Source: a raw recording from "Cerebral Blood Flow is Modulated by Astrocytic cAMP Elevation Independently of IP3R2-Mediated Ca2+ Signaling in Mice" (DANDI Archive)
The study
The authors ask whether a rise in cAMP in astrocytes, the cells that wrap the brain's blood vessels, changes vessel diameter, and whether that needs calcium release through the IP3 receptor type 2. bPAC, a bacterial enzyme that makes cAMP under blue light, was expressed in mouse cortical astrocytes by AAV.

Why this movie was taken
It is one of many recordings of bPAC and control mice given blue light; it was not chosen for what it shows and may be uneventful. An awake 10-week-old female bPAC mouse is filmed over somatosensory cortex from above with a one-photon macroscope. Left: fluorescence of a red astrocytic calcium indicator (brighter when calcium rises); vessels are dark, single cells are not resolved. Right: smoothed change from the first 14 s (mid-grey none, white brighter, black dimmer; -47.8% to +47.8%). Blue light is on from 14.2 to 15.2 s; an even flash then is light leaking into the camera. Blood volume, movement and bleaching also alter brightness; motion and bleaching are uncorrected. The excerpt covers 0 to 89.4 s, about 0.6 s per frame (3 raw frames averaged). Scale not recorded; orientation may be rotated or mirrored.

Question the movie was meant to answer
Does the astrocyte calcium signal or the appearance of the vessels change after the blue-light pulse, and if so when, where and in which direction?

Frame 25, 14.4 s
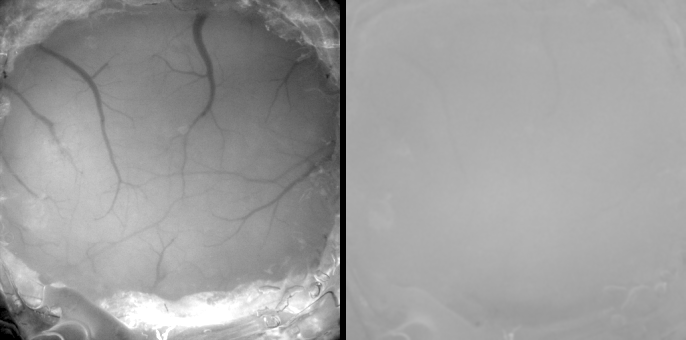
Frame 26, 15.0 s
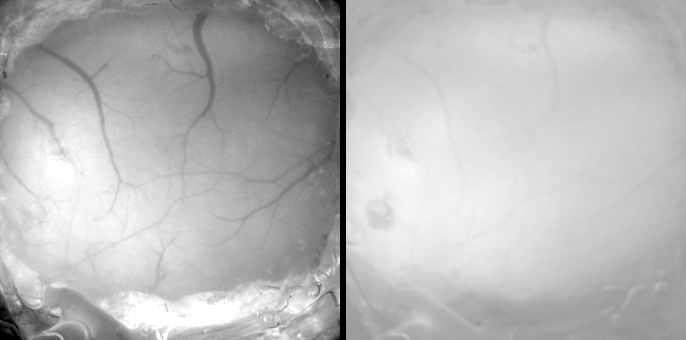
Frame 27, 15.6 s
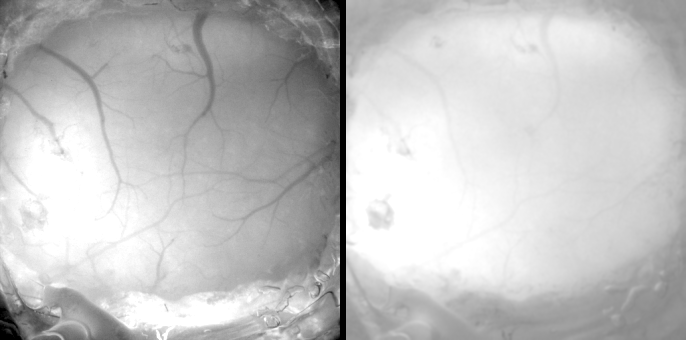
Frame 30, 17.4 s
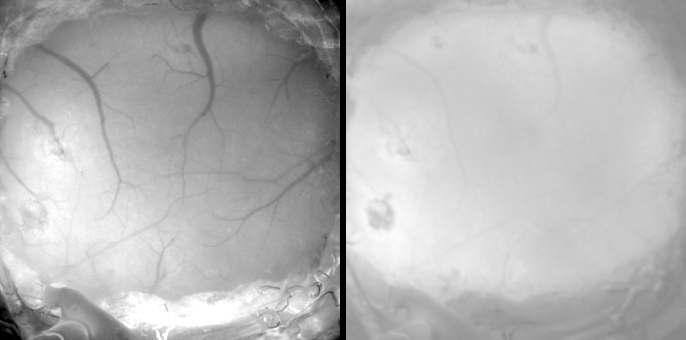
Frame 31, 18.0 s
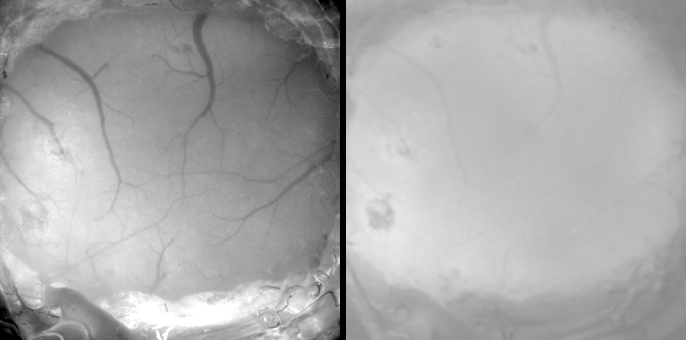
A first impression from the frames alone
A cAMP-making enzyme is followed within about a second by a window-wide astrocyte calcium signal that fades faster than cAMP should. Seen: the cortex rises to about 36% at 15.0 s and about 40% at 15.6 s, after the light has ended. It peaks at 15.6-16.2 s, loses half its height by about 19 s, and shows no travelling front. Earlier notes: a control mouse given the same pulse is back at baseline by 15.6 s, and other bPAC recordings repeat the rise. Known: bPAC cAMP in cultured neurons peaked about 1.2 s after a flash and halved in about 10 s [PMC8522238]. Inference: calcium seems to follow the onset or rate of cAMP rise rather than its level. This suggests a fast step that then desensitises, such as Epac/PLC or PKA acting on IP3 receptors or on influx, or an early calcium pool that empties. The leak hides the true latency.

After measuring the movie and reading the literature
Astrocyte brightening after a cAMP light pulse
In 5 of 5 recordings of mice whose astrocytes carry a light-driven cAMP enzyme, and 0 of 1 control recording, one second of blue light is followed by a brightening of the calcium indicator across the whole window that mostly fades within about five seconds, but cAMP was not recorded, so nothing here shows that it fades sooner than cAMP does.

What cannot be tested comes first. No cAMP was recorded, and there are no knockouts, blockers, light-dead enzyme, paired pulses or second control. Cause and mechanism are therefore inference.

What is seen is solid. After one second of blue light the astrocyte calcium indicator in this mouse brightens to 44% above the preceding seconds at 16.2 s and loses half by about 18.7 s. All 67 unsaturated tiles rise, within the same two frames. Movement is sub-pixel. The same rise occurs in 5 of 5 bPAC movies, from two or three mice, and in 0 of 1 control movie.

The reader's 15.0 s value is contaminated: that frame still holds light. At 15.6 s, the first clean frame, this mouse is at 42% and the control at 0.5%. Latency stays unresolved because three raw frames were averaged.

Is it calcium caused by cAMP? Probably, at 80%. The control's indicator reports events of 11-13%. Its leak resembles this mouse's, but is less than half that in 045 and 047. Some red indicators brighten under blue light without calcium, and the indicator is not named. Against that, all 5 bPAC movies are higher at 16.2 than at 15.6 s, though clearly so in only two. Mice can also respond to a visible LED; this single control did not.

Does it fade faster than cAMP should? Not shown. The comparison value is a channel current in cultured neurons after a 50 ms flash. Unstimulated events here, 7 in all, have a median half-decay of 1.9 s, and 17 of 19 later events end faster than the evoked response in their movie, although small events are biased short. Nor is the fade complete: the lower envelope stays raised at 20-30 s in 5 of 5 bPAC movies and not in the control, but weakly in 047, and in 053 hardly above its pre-light range. An ordinary self-ending calcium transient plus a weak slow phase explains this as well as desensitisation, which I put at 25%.

The source paper could not be found. Its title and the record suggest that evoked calcium was measured. The nearest known work opened reports astrocyte calcium with some Gs-linked tools but not others; what may be new is the seconds-scale shape with a receptor-free cyclase in awake cortex. Largely, this movie shows what the experiment was built to show. The next step is a cAMP sensor under the same pulse, with more controls.

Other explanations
1. Generic self-limiting calcium transient, cAMP perhaps still high: about 50% as the reason for the fast fall. For: 7 of 7 unstimulated events decay in 2.4 s or less, and 17 of 19 later ones faster than their movie's evoked response. Against: 2 of 19 are slower, the evoked one is several-fold larger, and small events are biased short. Overlaps with the reader's 'calcium pool empties'.
2. Tail is calcium that follows cAMP: about 30%. For: envelope raised in 5 of 5 bPAC movies beyond each movie's late-record windows, not in the control. Against: weak in 047, few frames above pre-light maximum in 053, non-stimulus events and blood volume overlap it, and the two-exponential fit could not be identified in 4 of 5 bPAC movies.
3. Blue-light photoswitching of the red indicator as main source: about 8%. For: mApple-based red indicators brighten under blue light without calcium; the indicator is not named; leak was larger in 045 and 047. Against: control 0.5% at 15.6 s; rise after the light, clear in 2 movies only.
4. Startle by the LED: about 8%. For: this group saw equal dilation in control mice and suspected visual sensing of the LED; startle raises astrocyte calcium without detectable cAMP; 045 and 047 shift 0.41 and 0.59 px around the pulse. Against: control shows none; main moves 0.16 px at most.
5. Blood volume: under 3% for the peak (too large and fast, inference); may shape the tail.
6. Light leak: frames 25-26 only.

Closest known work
NEAREST OPENED: PMC10083367, a review: Gs-DREADD in hippocampal astrocytes raises cAMP and can raise calcium by unknown routes (the authors suspect promiscuous Gq coupling); another Gs receptor, Rs1, raises cAMP with no calcium effect. Same: astrocyte calcium after a cAMP-raising tool. Left as new relative to it: a receptor-free cyclase, awake cortex, seconds-scale shape (fast fall plus weak tail). The source paper may already hold this.
PMC6981284 (opened): cortical astrocytes, calcium peaks at 7 s and cAMP at 42 s after foot shock; air puff raises calcium without cAMP. Differs: noradrenaline drives the two by separate receptors.
PMC8522238 (opened): bPAC-driven current in neurons, peak 1.2 s, half-time 10 s after 50 ms. Differs in cell, pulse and readout.
PMC5544736 (opened): bPAC cAMP in HeLa cells, size and duration depend on light duration; no astrocyte calcium with bPAC in the passages read.
PMC12554215 (opened): red-light cyclase in cortical astrocytes changes plasticity and blood flow; plasticity does not need IP3R2. Astrocyte calcium time course not found in the passages read.
PMC10487464 (opened): same group, optical Gq astrocyte calcium; control vessels also dilate to the LED.
PMC13355343 (opened): mainly calcium driving cAMP in olfactory bulb, the opposite direction.
PMC13360413 (opened): cAMP sensor usable with bPAC and calcium dye; a method.
PMC13167472 (opened): red-indicator photoswitching.
PMC11372221 (abstract only): Gs receptors release calcium by G-beta-gamma/PLC, a route a cyclase would bypass (inference).

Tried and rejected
PROCESSING. Averaging three raw frames cannot make a peak of several seconds, but it mixes leak into frame 26, blurs latency to 0.6 s and could hide a fast front. The clip covers raw frames 255-704 of 1600, so slow return and later pulses are unseen. Smoothing and the change panel do not make the rise: it is present in unsmoothed left-panel counts. Clipping flattens the brightest area; saturated pixels were dropped. A one-photon view mixes depths and blurs space, which can feign simultaneity.

REJECTED. Movement as cause in main, duplicate frames, leak alone from frame 27 on.

WENT AGAINST OR FAILED. Leak/response fit gave negative leak in some frames, so no latency is claimed. Two-exponential fit not identifiable in 4 of 5 bPAC movies. Evoked map matches non-stimulus events in 045, 047, 056 (r 0.75-0.95) but poorly in this mouse's main (-0.55 to 0.62) and 053 (-0.24 to 0.88), so map match is not evidence here. Non-brain pixels also rise after light in bPAC movies, probably scatter. 2 of 19 later events decay slower than the evoked one. Tail is weak in 047, and in 053 the 4 of 33 frames above pre-light maximum equal the control's 4 of 33. My first report counted the 4 other movies as two certain further mice, pooled pre- and post-light events, and described leak as matched; all three are corrected.

